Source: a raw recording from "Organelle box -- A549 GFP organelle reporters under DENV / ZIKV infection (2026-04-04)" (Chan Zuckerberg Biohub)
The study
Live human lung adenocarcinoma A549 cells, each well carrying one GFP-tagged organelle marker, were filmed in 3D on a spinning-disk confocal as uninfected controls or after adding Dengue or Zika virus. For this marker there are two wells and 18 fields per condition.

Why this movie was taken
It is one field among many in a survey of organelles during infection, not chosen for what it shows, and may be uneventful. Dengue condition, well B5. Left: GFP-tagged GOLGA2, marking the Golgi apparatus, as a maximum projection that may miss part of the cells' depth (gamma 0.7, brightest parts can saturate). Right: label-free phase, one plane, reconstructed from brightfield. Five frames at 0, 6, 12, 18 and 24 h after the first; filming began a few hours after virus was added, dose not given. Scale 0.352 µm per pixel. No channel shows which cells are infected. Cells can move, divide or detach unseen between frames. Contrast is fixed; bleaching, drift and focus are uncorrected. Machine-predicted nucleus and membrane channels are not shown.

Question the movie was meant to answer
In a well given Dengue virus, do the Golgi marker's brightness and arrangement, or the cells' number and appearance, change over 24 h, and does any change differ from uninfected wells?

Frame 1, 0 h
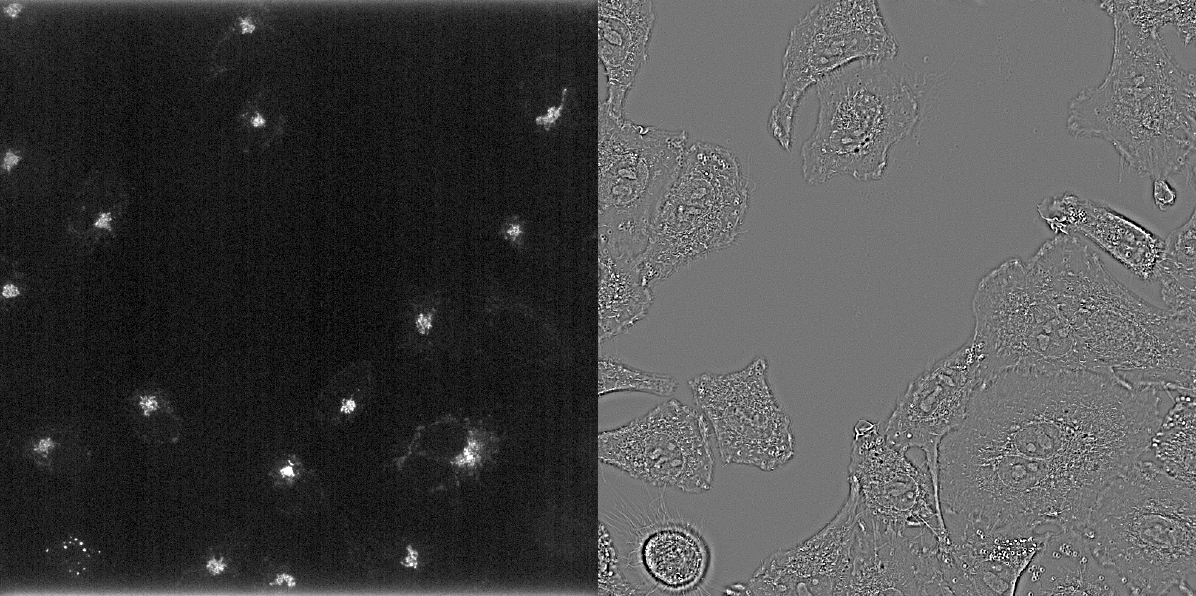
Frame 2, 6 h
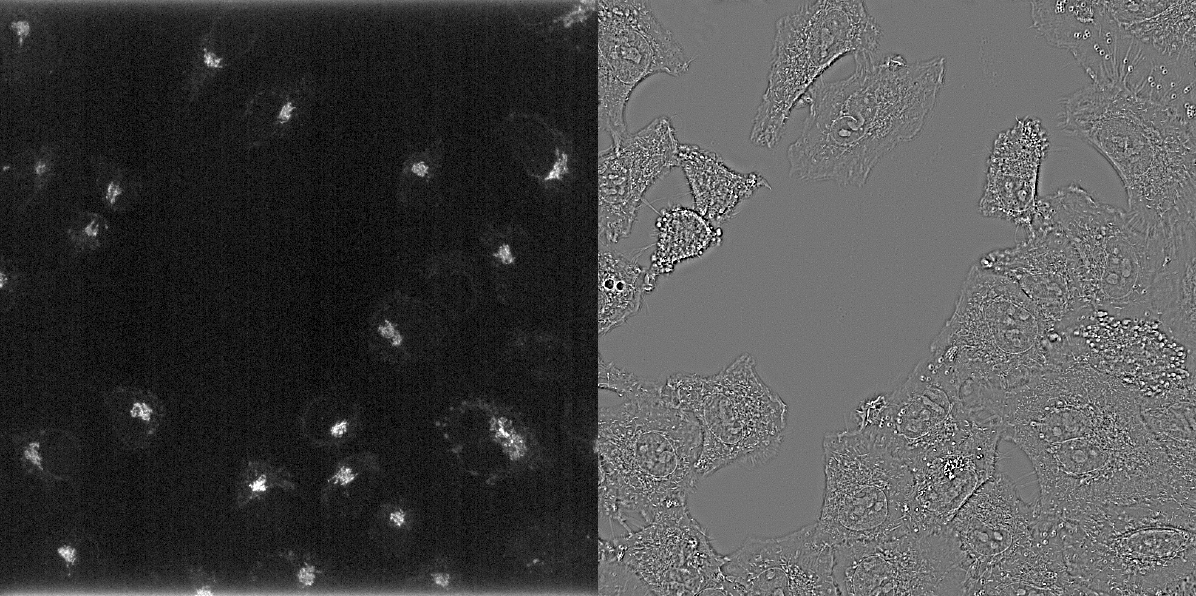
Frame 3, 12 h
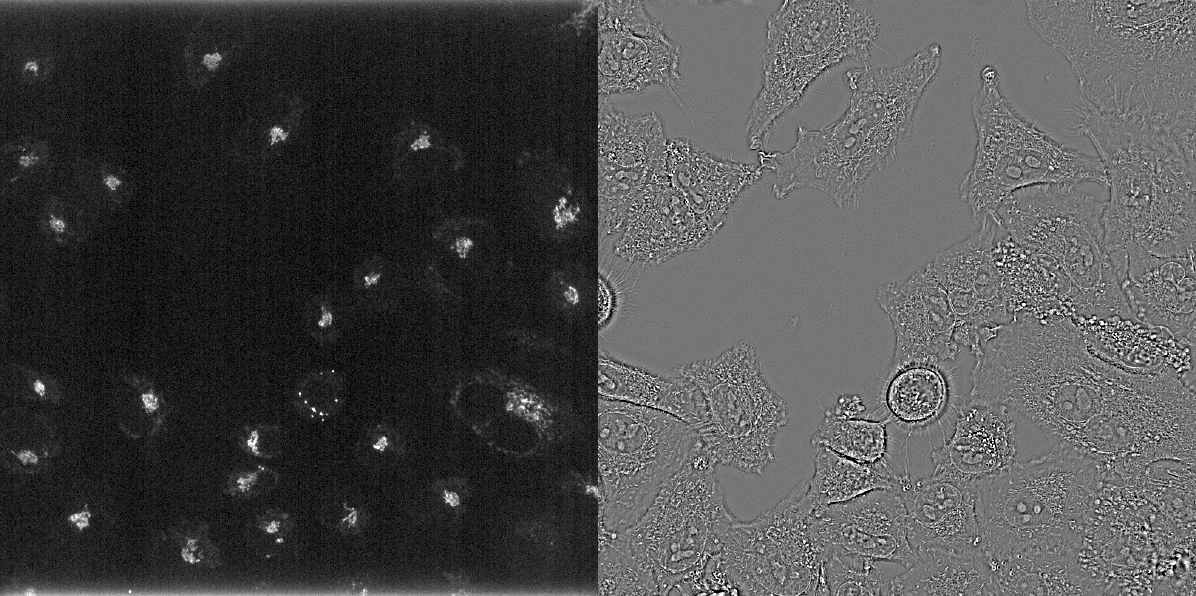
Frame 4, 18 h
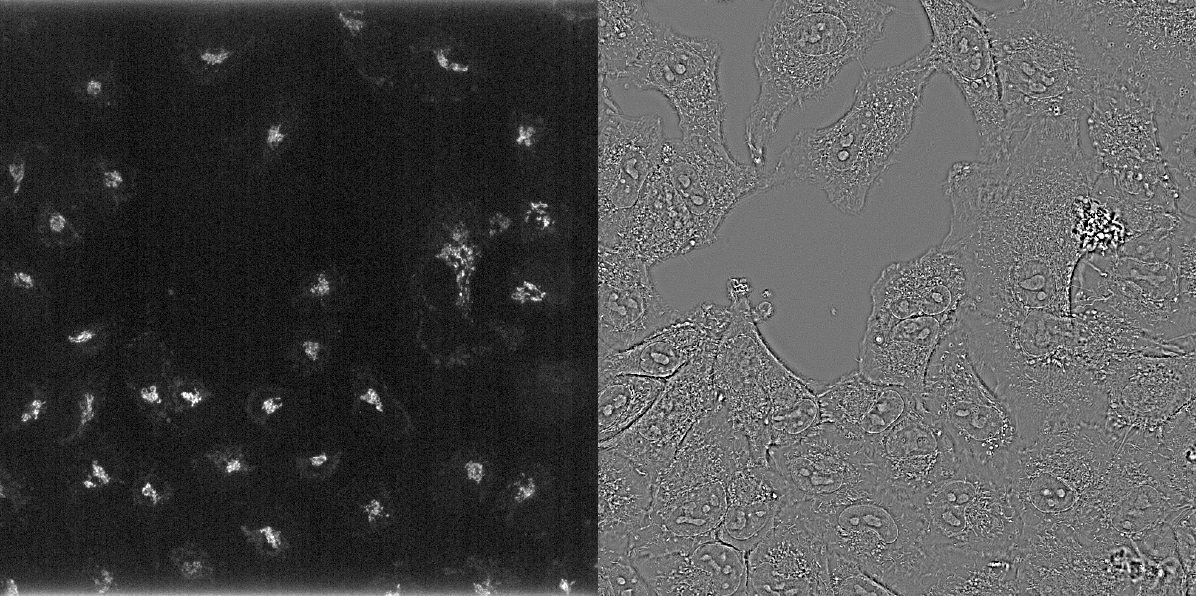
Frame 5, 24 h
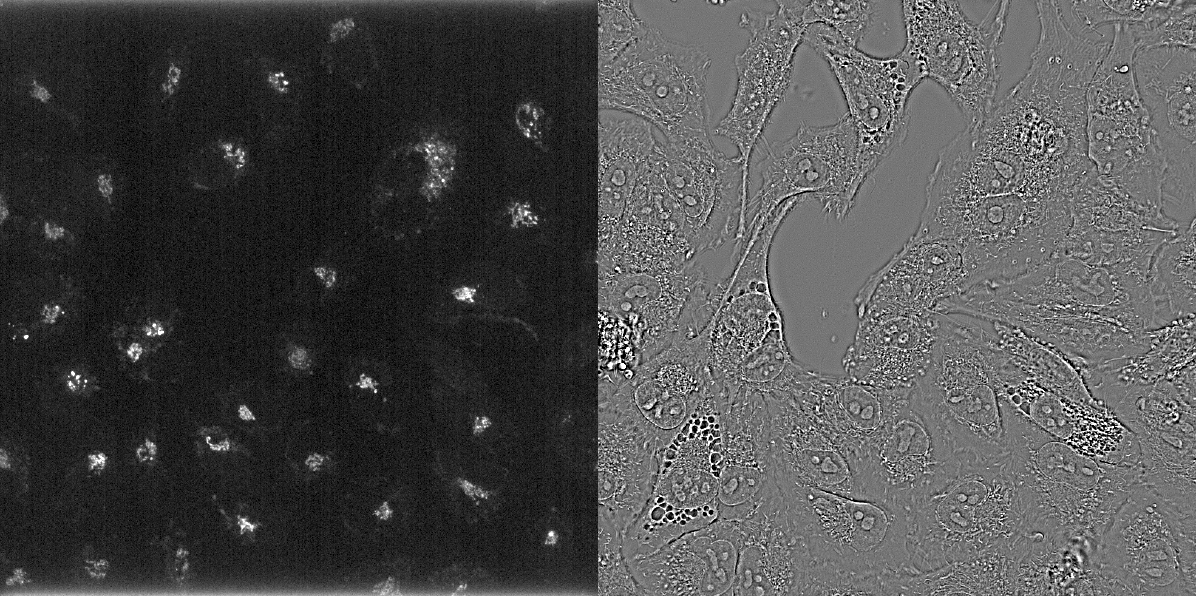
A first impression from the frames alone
Large vacuoles fill several separate cells within one six-hour interval, and near the gap they line the cell margins. Seen: no comparable large vacuoles at 18 h. At 24 h they crowd one lower-left cell, form rows along the margins of cells bordering the gap, and appear with dense smaller vesicles in a cell on the right, while neighbours are spared. Companion notes found such cells in all three Dengue fields and not in three uninfected ones. Known: Zika can produce ER-derived vacuoles. Inference: rows at the margin fit macropinosomes or swollen endosomes at least as well as dilated perinuclear ER, so there may be two vacuole types. Phase contrast alone cannot give the origin.

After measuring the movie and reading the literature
Some dengue-exposed cells fill with large vacuoles late
In three of three dengue-exposed fields, a few lung cells contained clusters of clear bubbles about 3 to 5 µm wide at 24 hours of filming, while none of two uninfected fields had such a cell; what the bubbles are, and whether those cells were infected, was not tested.

What could not be tested comes first: which cells are infected, what compartment the vacuoles are, and what becomes of the cells. The data have no marker for any of these.

The observation holds. In the main Dengue field no cell has clustered large vacuoles through 18 h; at 24 h four plainly do and a fifth probably does. They are round, dark and bright-rimmed, 2.6-4.9 µm across in 51 hand-marked examples from two wells. Such cells occur at 24 h in 3 of 3 Dengue fields, 0 of 2 uninfected fields, and not clearly in the one Zika field, where dying cells dominate. Scoring was by eye and unblinded, and cells were not counted.

Evidence against a clean result: a control holds one isolated large vacuole at 18 h and a Dengue cell has two at 6 h, so only clusters discriminate. The ring detector gives more strong hits in Dengue (132, 170, 90) than controls (14, 28) at 24 h, but also 142 in Zika, and at its loosest threshold it does not separate DENV_0 from a control. In DENV2_2 the signal rises at 12 h, with a dark-holed cell visible, so a single 18-24 h onset is not general. Some vacuolated cells lie near dying ones.

Imaging limits: phase is one reconstructed plane, so vacuoles above or below it, in controls too, could be missed; Golgi is a maximum projection, so 'inside' and 'outside' are two-dimensional. Sharp neighbours make a focus artefact unlikely. Six-hour sampling hides the speed of onset.

The margin claim needs narrowing. Two of four plain main-field cells have vacuoles near the gap edge. In 8 of 8 cells examined, large vacuoles lie mainly outside the Golgi-containing zone, in deep-sheet cells too. Where a cell is narrow that shell meets its margin. This weakens gap-specific macropinocytosis, not endosomal origin in general. Large and small vacuoles share single cells, so two types are not required.

Best explanation: dengue-exposure-associated late vacuolation of a few cells (about 75%, inferred). ER and endosomal origins are nearly equal; the experiment's ER and LAMP1 lines could help decide.

No paper accompanies the record. The nearest paper opened reports vacuolated leukocytes in dengue-exposed blood; Zika vacuolation is established, its original unreadable. What may be new is only the A549 case and its layout. A new case of a known kind, of moderate interest.

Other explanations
1) Macropinosomes formed specifically at gap margins: for, 2 of 4 plain main-field cells have vacuoles near the gap; against, the other 2 and the DENV_0 cells are deep in the sheet with a similar layout. About 10%. Macropinosomes or swollen endosomes not tied to a gap remain open (about 40%).
2) Two vacuole types: small and large co-exist in single cells, so not needed, not excluded; about 15%.
3) Medium exhaustion, crowding or phototoxicity: controls filmed on the same schedule look, by eye (not counted), at least as full at 24 h and lack such cells. About 15%, including as a co-factor.
4) Well or virus-preparation effect without infection (no mock or inactivated control is described): cannot be tested; part of the 75%.
5) Lipid droplets: expected bright; these are dark. Under 5%, depending on the phase sign.
6) Focus, plane or reconstruction: phase grey SD also rises in controls (main 24.0 to 34.8; uninfected_5 23.2 to 34.0) without vacuole clusters, and neighbours are sharp. Under 5% for the vacuoles themselves.
7) Response to adjacent dying cells: for, DENV_0 and DENV2_2 vacuolated cells have dying cells or debris close by, and the lower-left main cell lies a few cell-widths from a dying clump at the left edge; against, the other three plain main cells have none adjacent. About 15%.

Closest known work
Nearest opened: PMC8121593 (passages): dengue-exposed human blood shows many vacuolated leukocytes within a day, correlated with TNF-alpha; authors speculate an ER origin. Same virus and kind of change. Differs: blood cells, no origin shown. Left as new: the same kind of change in A549 epithelial cells, with its layout around the Golgi, in 3 fields.
PMC6971992 (passages): review; Zika vacuoles are ER-derived, PI3K/Akt-sensitive, ending in paraptosis-like death. Different virus.
PMC7508361 (passages): Zika in human myoblasts, strong vacuolization by EM at 48 h. Different virus and cell.
PMC5470047 (Monel 2017, Zika vacuolization): tried, not in the open collection; whether it tested dengue or A549 is unchecked.
PMC9640912 (opened): live dengue ER reporter; no match for vacuol, A549 or cytopathic.
PMC13288479 (opened): West Nile and Zika in A549; no match for vacuol or Golgi.
PMC9555206, PMC7697661 (not opened, openings): Zika vacuoles in neural progenitors.
PMC9267113 (not opened, opening): drug-induced vacuoles in A549, described there as methuosis.

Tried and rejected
Detector counts as a measure of vacuolated cells: rejected (dying cells, edges, many misses; at the loosest threshold uninfected_5 gives 5 clusters against 6 in DENV_0; Zika scores as high as Dengue without clear vacuoles). Distance to free edge: rejected, since texture smoothing inflates it and the mask found no gap in DENV_0. Gap specificity: narrowed to 2 of 4 plain main cells. Golgi loss in vacuolated cells: by eye the Golgi remains compact or in fragments; not quantified. Not run: blinded scoring, cell counts, the other 13 or more Dengue and uninfected fields (5-movie limit).

